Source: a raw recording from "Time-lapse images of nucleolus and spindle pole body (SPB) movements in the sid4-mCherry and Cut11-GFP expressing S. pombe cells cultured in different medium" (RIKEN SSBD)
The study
Live fission yeast (Schizosaccharomyces pombe) grown in five media (YEA with 3% glucose, YEA with 0.04% glucose, YEA with 3% glucose and NH4Cl, EMM, EMMG) were filmed to learn how nutrients affect movements in the nucleus. Each medium was imaged on a single day.

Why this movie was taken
It is one of several fields in YEA with 3% glucose, taken here as the reference medium. Nobody chose it for what it shows, so it may be uneventful. Green: Cut11-GFP, nuclear envelope. Magenta, taken about 5 s after green: a red marker of uncertain identity, listed as Sid4-mCherry (spindle pole body) but in a dataset named "nucleolus"; the labelled body is about 1 µm wide, so probably nucleolar (inference). Overlap is white; cell bodies are faint background. Single panel, 512 x 512 px, 0.16 µm per pixel. Spinning-disk confocal, 60 frames 30 s apart, 0.5 to 30.0 min after acquisition began. Twelve wholly black frames are missing files, not events. Maximum projections of 41 planes 0.2 µm apart, lightly smoothed, so depth is lost and envelopes can look like mottled discs; contrast is fixed, with no bleaching or drift correction. No stimulus is recorded; temperature and time in the medium are unknown.

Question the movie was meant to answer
How, if at all, do the nuclear envelope and the red-marked body move or change shape over 30 min in this medium?

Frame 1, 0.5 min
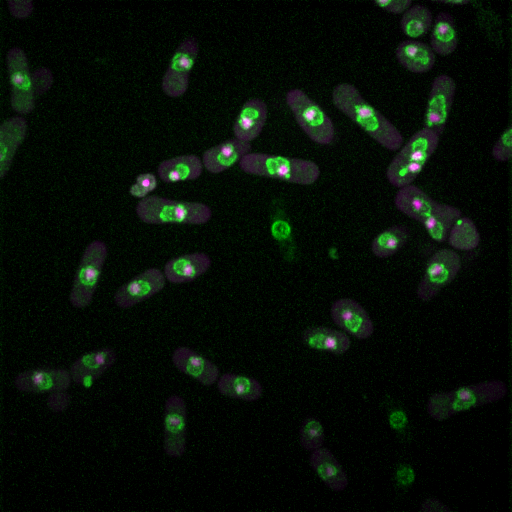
Each fission yeast cell normally carries one nucleus, and Cut11-GFP outlines its envelope because Cut11 is a nuclear pore membrane protein; in other work it also gathers at the spindle pole bodies during mitosis. That mitosis is closed: the envelope stays largely intact while a spindle inside stretches the nucleus into two. In interphase, microtubules push on the nucleus and hold it near mid-cell, while the nucleolus fills one side of it. The movie asks how much the envelope and the red-marked body move or deform in glucose-rich medium without any added stimulus.

Most cells now look interphase, with one nucleus and one marked body. That body is broad and sits to one side, which suits a nucleolus better than a point-like pole body. The nuclei are not all round: several, including those in long cells probably nearing division size, are lobed, with the body occupying one lobe or bulging beside the main envelope. Two neighbouring sites on one side of the field each show paired marked bodies with envelope between or around them, so nuclear division or abnormal segregation is possible; later frames must decide. A few Cut11 rings lack the red marker and a clear cell body, probably dying or damaged cells.

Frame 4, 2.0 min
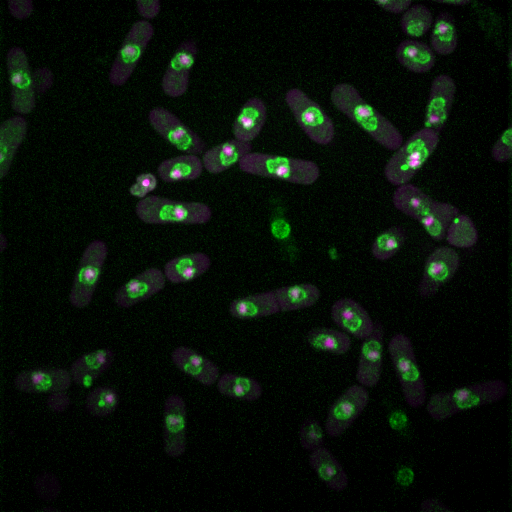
The resident nuclei mostly hold their shape and place over these 90 seconds. Each lobed envelope keeps its lobe, and the marked body stays on the same side of it, so the lobes are lasting features of these nuclei rather than brief deformations by microtubule pushing.

The extra cells are probably settling from suspension, since they arrive full-sized in empty medium within 30 seconds, far too fast for growth or division. One first showed only faint cytoplasm and then its nucleus, as if sinking into the imaged depth. Another brought two well-separated nuclei, each with its own body, probably a cell late in division or a pair of unseparated daughters.

At one of the two paired sites the bodies drew closer instead of apart; at the other their spacing barely changed. In other work, anaphase B spindles lengthen by roughly 1 µm per minute, so ongoing anaphase now looks unlikely at either site. Overlapping nuclei or abnormal segregation remain possible.

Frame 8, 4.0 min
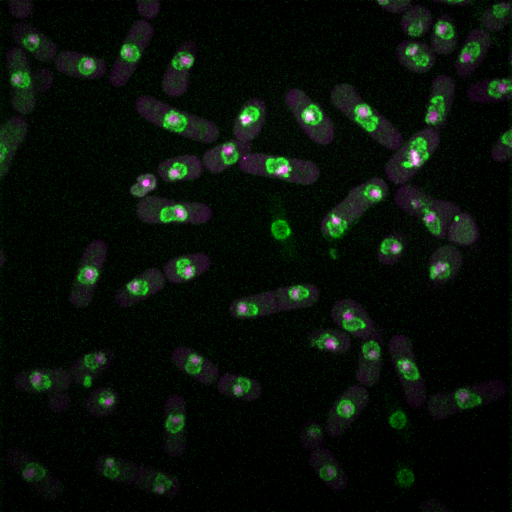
The nuclei keep their overall arrangement, but some envelopes flex within it. In one cell near a crowded cluster, the Cut11 outline beside the marked body flattens from a rounded lobe into a crescent, while the body stays on the same side. That refines the earlier view: a lobe can persist while its contour changes over a minute or two, perhaps through microtubule pushing on a slack envelope, although a slight nuclear rotation would look similar in projection.

More cells settle, and one that landed by 2 min apparently tips flat: its projected length rises from about 10 to 15 µm within a minute, far too fast for growth, so its altered nuclear outline is probably a new viewing angle.

A newly landed cell has nuclei about 7.7 µm apart, each with its own body, fitting completed nuclear division before cell separation. At one paired site, the bodies now appear nearly continuous, further weakening ongoing anaphase there; overlap or reshaping of one body remains possible. At the other, one nucleus dims, its body losing about half its signal and its Cut11 outline breaking into fragments, while its partner barely changes. It is probably tilting out of the imaged depth, since bleaching would dim both, though damage to that nucleus is also possible.

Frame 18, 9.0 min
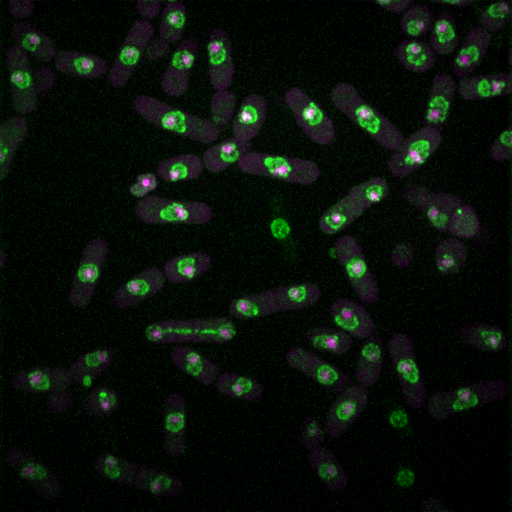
One cell now shows closed mitosis directly, in late anaphase. Two daughter nuclei, with marked bodies 11 µm apart, are linked by a thin Cut11-lined bridge that is already interrupted: two dark gaps flank a small Cut11 remnant near mid-cell. A spindle inside probably stretched it, as in other fission yeast work, and nuclear pores are probably already leaving its centre, though membrane without Cut11 could still connect the halves. Each daughter has its own marked body inside the nucleus rather than clearly at its outer tip, which mildly favours a nucleolar label. This cell settled after 7.5 min already dividing, so its elongation was not recorded.

The resident nuclei instead flex around fairly stable positions. The crescent-shaped envelope near the cluster rounds up by about 6.5 min and is broad again at 9 min, while its body stays on the same side. In a binucleate cell, one nucleus tapers toward mid-cell and rounds up more than once as nuclear spacing changes by less than 1 µm. Microtubule forces on a slack envelope, or rotation, could explain this.

A small, probably upright cell loses its nuclear outline but keeps faint cytoplasm, and the dimming nucleus at the nearby paired site also disappears. Both more likely left the imaged depth than broke down.

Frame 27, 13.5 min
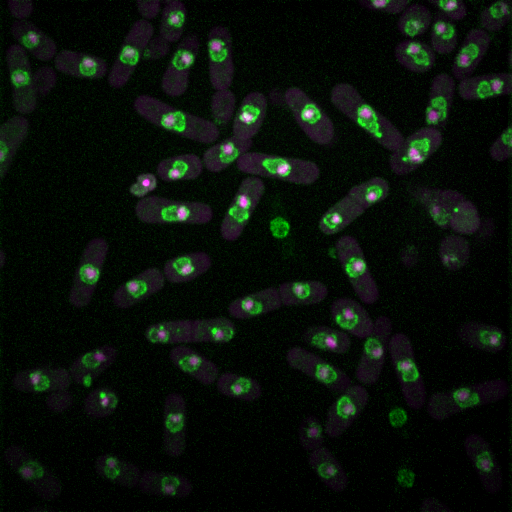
The dividing cell finishes separating its daughter nuclei. The Cut11 bridge opens a wider gap at mid-cell by 9.5 min and by 10.5 min survives only as two stubs. By 12.5 min these have shrunk to scattered spots, with a bright remnant on one daughter's inward side. In other fission yeast work, nuclear pores disassemble at the bridge centre, where the envelope opens locally as the spindle comes apart; that probably happens here, though loss of Cut11 alone cannot time membrane fission. The daughter nuclei then widen into rounder envelopes and move inward, their marked bodies going from about 11 to 9 µm apart, as expected once the spindle stops holding them at the cell ends.

The settled binucleate cell lengthens by roughly 1 µm and notches at its middle, probably as its septum splits and turgor rounds the new ends.

Among interphase-looking nuclei, one in a long cell tapers toward a bright Cut11 tip along the cell axis, possibly from microtubule force. Elsewhere, bodies mostly keep their sides, while two more cells settle.

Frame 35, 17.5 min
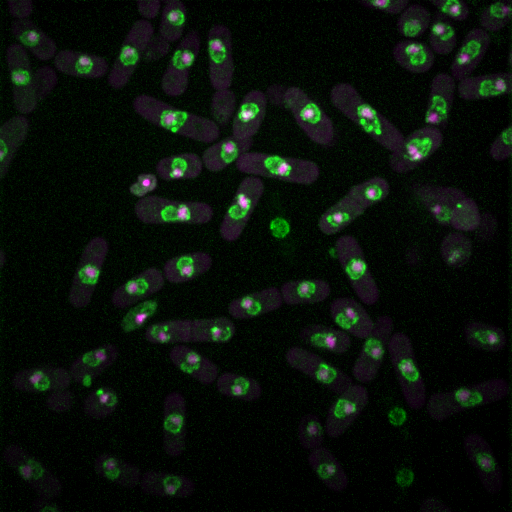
The divided cell keeps both daughter nuclei apart while they relax toward mid-cell. Their marked bodies draw in a little further, from about 9.3 to 8.8 µm apart, and the last Cut11 spots between them fade, while a bright patch stays on one daughter's envelope. This fits clearance of bridge remnants after spindle release, although spots could also leave by diffusing or bleaching. A dark line now crosses the cytoplasm at mid-cell, probably the new septum. The earlier-settled binucleate cell goes further: its daughters part at the septum, and their marked bodies move from 8.5 to 9.4 µm apart as the new ends round up.

Interphase-looking nuclei mainly change contour. One tapered envelope rounds up between 16 and 17 min. Another stretches into a pear along its cell's axis by 16 min, then narrows between its two lobes, with Cut11 now partly surrounding the body. Such reversible changes suit microtubule forces on a pliable envelope.

In two long cells, bright Cut11 spots appear on the nucleus: a row of beads in one from 16.5 min and a bead bulging from the edge of the other by 17.5 min. Cut11 gathering at spindle poles on mitotic entry is possible, but so are envelope blebs, since neither nucleus has elongated.

A small cell newly settled by 16 min has diffuse Cut11 signal and a compact body, so it is probably damaged.

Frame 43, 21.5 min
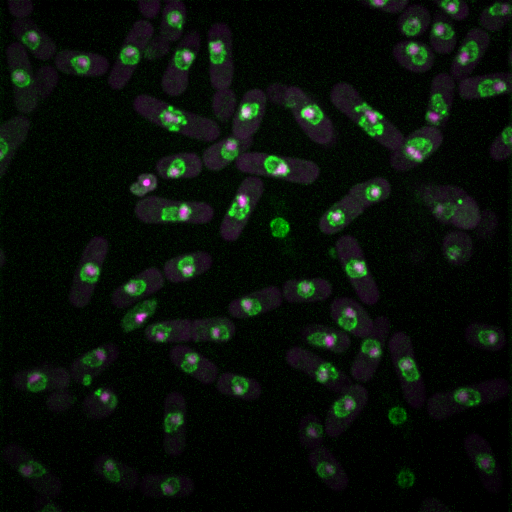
Cut11 is gathering into bright clusters around several nuclear envelopes, most strongly in two long cells. In one, the row of beads grows until, by 21.5 min, coarse patches cover much of a broader envelope. In the other, spots multiply around the rim. With well over two sites and no spindle-like elongation, recruitment to the spindle poles cannot explain the whole pattern. That does not exclude mitotic entry: in other work, the fission yeast envelope gains about a third in area during mitosis through Cdk1 control of the lipin Ned1 (PMC4728079), so folds or blebs of newly added envelope are one good guess. Pore clustering is another; imaging stress is possible but untested. Projection cannot separate folds from clusters.

The marked bodies remain with these nuclei, so the envelope changes more than the body does. Elsewhere, the nucleus with a body bulging from one end becomes a smoother oval enclosing more of it, another reversible contour change. The divided cell's daughters hold their spacing between about 8.3 and 9 µm, suggesting their relaxation has largely ended.

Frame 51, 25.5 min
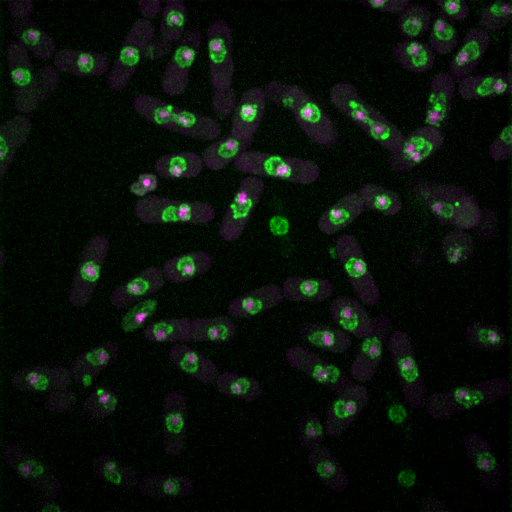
Two long cells now enter anaphase of closed mitosis, and they are the two whose envelopes had gathered the most Cut11 clusters. Their marked bodies stretch and begin to split from 23 to 23.5 min, and one nucleus narrows into a rod by 24 min. By 25.5 min both are dumbbells, with Cut11-lined lobes joined by a neck and marked bodies about 3.7 µm apart in each, probably driven by spindle elongation. Spindle poles alone still cannot account for so many spots.

The coarse patches thin as the nuclei stretch, most completely in one dumbbell, while the other keeps beads near its outer ends. The clusters may have been folded reserve membrane, drawn out to cover the larger surface of two nuclei. Each body lies within its lobe rather than at the outer tip, again favouring a segregating nucleolus.

At least three other beaded nuclei have not divided. In the remaining settled binucleate cell, one daughter pivots abruptly between 21.5 and 22 min, as expected when the septum cleaves.

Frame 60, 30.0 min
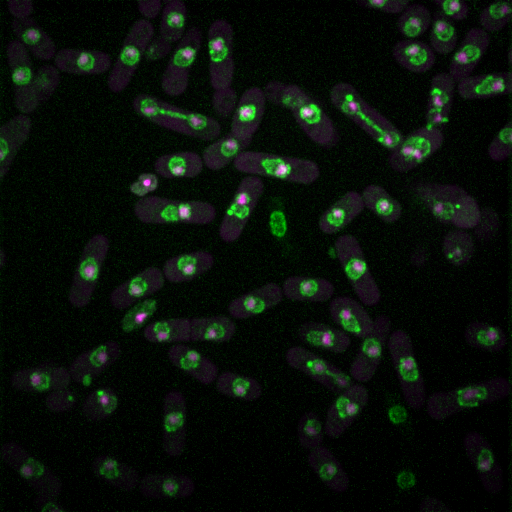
The two dividing nuclei carry on through anaphase B, with spindles probably driving the daughters apart inside a still-continuous envelope. The marked bodies reach 7.7 and 8.0 µm apart, separating at 0.9–1.0 µm per minute, and the neck draws out into a long, thin Cut11-lined bridge that has not yet broken. One daughter keeps a large Cut11 bead at its outer tip, so not all the clustered material is drawn into the bridge.

Two more nuclei follow. In a heavily beaded one, the body elongates by 27.5 min, resolves into two by 28 min, and these are only 2.7 µm apart at 30 min. Another stretches from 27 min into lobes joined by a narrow neck, its bodies 4.6 µm apart at 30 min. A fifth, beaded nucleus may be next, as its body lengthens from about 1.6 to 2.2 µm in the last two minutes. Beading before division in further cells strengthens its link to mitosis, perhaps as reserve envelope. It is not a sure sign, though: another beaded nucleus extends a chain of Cut11 spots from 27 to 28 min, retracts it by 28.5 min, and stays undivided.

The nucleus with two marked bodies at the former paired site keeps them 1–1.5 µm apart without elongating, so it is not in anaphase. One Cut11 ring lacking the red marker lengthens into an oval by 30 min, so that cell may be alive. Most other nuclei hold position; the large movements here belong to mitosis.

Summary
Fission yeast divides its nucleus inside a largely intact envelope. In other work, microtubules keep the interphase nucleus near mid-cell and a spindle within it stretches it at mitosis. Here most nuclei held position for 30 min while their Cut11-lined contours flexed. Lobes flattened and rounded (4 to 9 min) or stretched into pears (16 to 17.5 min), and the marked body usually kept its side. One nucleus with two marked bodies kept them within 2 µm and never divided.

One cell settled already in late anaphase. Its Cut11 bridge was already gapped near mid-cell at 9 min, reduced to stubs at 10.5 min and to spots by 12.5 min. The daughters then drew inward from about 11 to 9 µm apart, and a septum line appeared. From about 16.5 min, Cut11 gathered into beads around several nuclei. Two of these became dumbbells by 25.5 min and reached about 8 µm body spacing at 30 min, still bridged. Two more began dividing from about 27 min. Two settled binucleate cells separated their daughters, one between about 11 and 17.5 min, the other abruptly at 22 min.

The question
The movie answers it partly. Interphase nuclei barely travel (median shift of the marked body about 0.5 µm from 9 to 30 min), but their envelopes deform reversibly over minutes, more than the marked body does (4 to 17.5 min). Large movements belong to division: envelope and body split together, and in the two leading cells the bodies separate at roughly 1 µm per minute (25.5 to 30 min). In the cell that settled in anaphase they draw inward as the bridge breaks up (10 to 17.5 min). Each body lies within its daughter lobe, which suits a nucleolus better than a pole body. Projection cannot distinguish rotation from reshaping, settling cells tip, and microtubules are unlabelled, so the forces are inferred. One field in one medium cannot show a nutrient effect.

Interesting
1. Cut11 beads appeared before elongation in several nuclei (from about 16.5 min) and thinned as they stretched. They could be folded reserve membrane or clustered pores; in other work the envelope grows by about a third in mitosis (PMC4728079). Two other fields in this medium also show beading before division, so the link to mitosis is well supported, although one beaded nucleus here and one there stayed undivided. Test: image a second pore protein, a membrane marker and a spindle marker together, and vary the light dose.

2. In some nuclei the marked body sits in its own lobe beside the main Cut11 outline throughout the movie, as in the long cell next to the small bright pair. Envelope around the nucleolus may expand preferentially, as reported in budding yeast (PMC12090705), but in fission yeast lacking the lipin Ned1 envelope flares were not strictly tied to the nucleolus (PMC4728079). Persistence is clear; the cause is a guess. Test: use a confirmed nucleolar marker in 3D, and perturb lipid synthesis and microtubules separately.

3. No nucleus present from the early minutes visibly began elongating until about 23.5 min, then four did within five minutes. Another field in this medium already has an anaphase cell at its start, and one cell settled here in late anaphase, so a delay shared by all cells is unlikely; chance could explain so few events. Test: film longer, in many fields, with varied settling times.

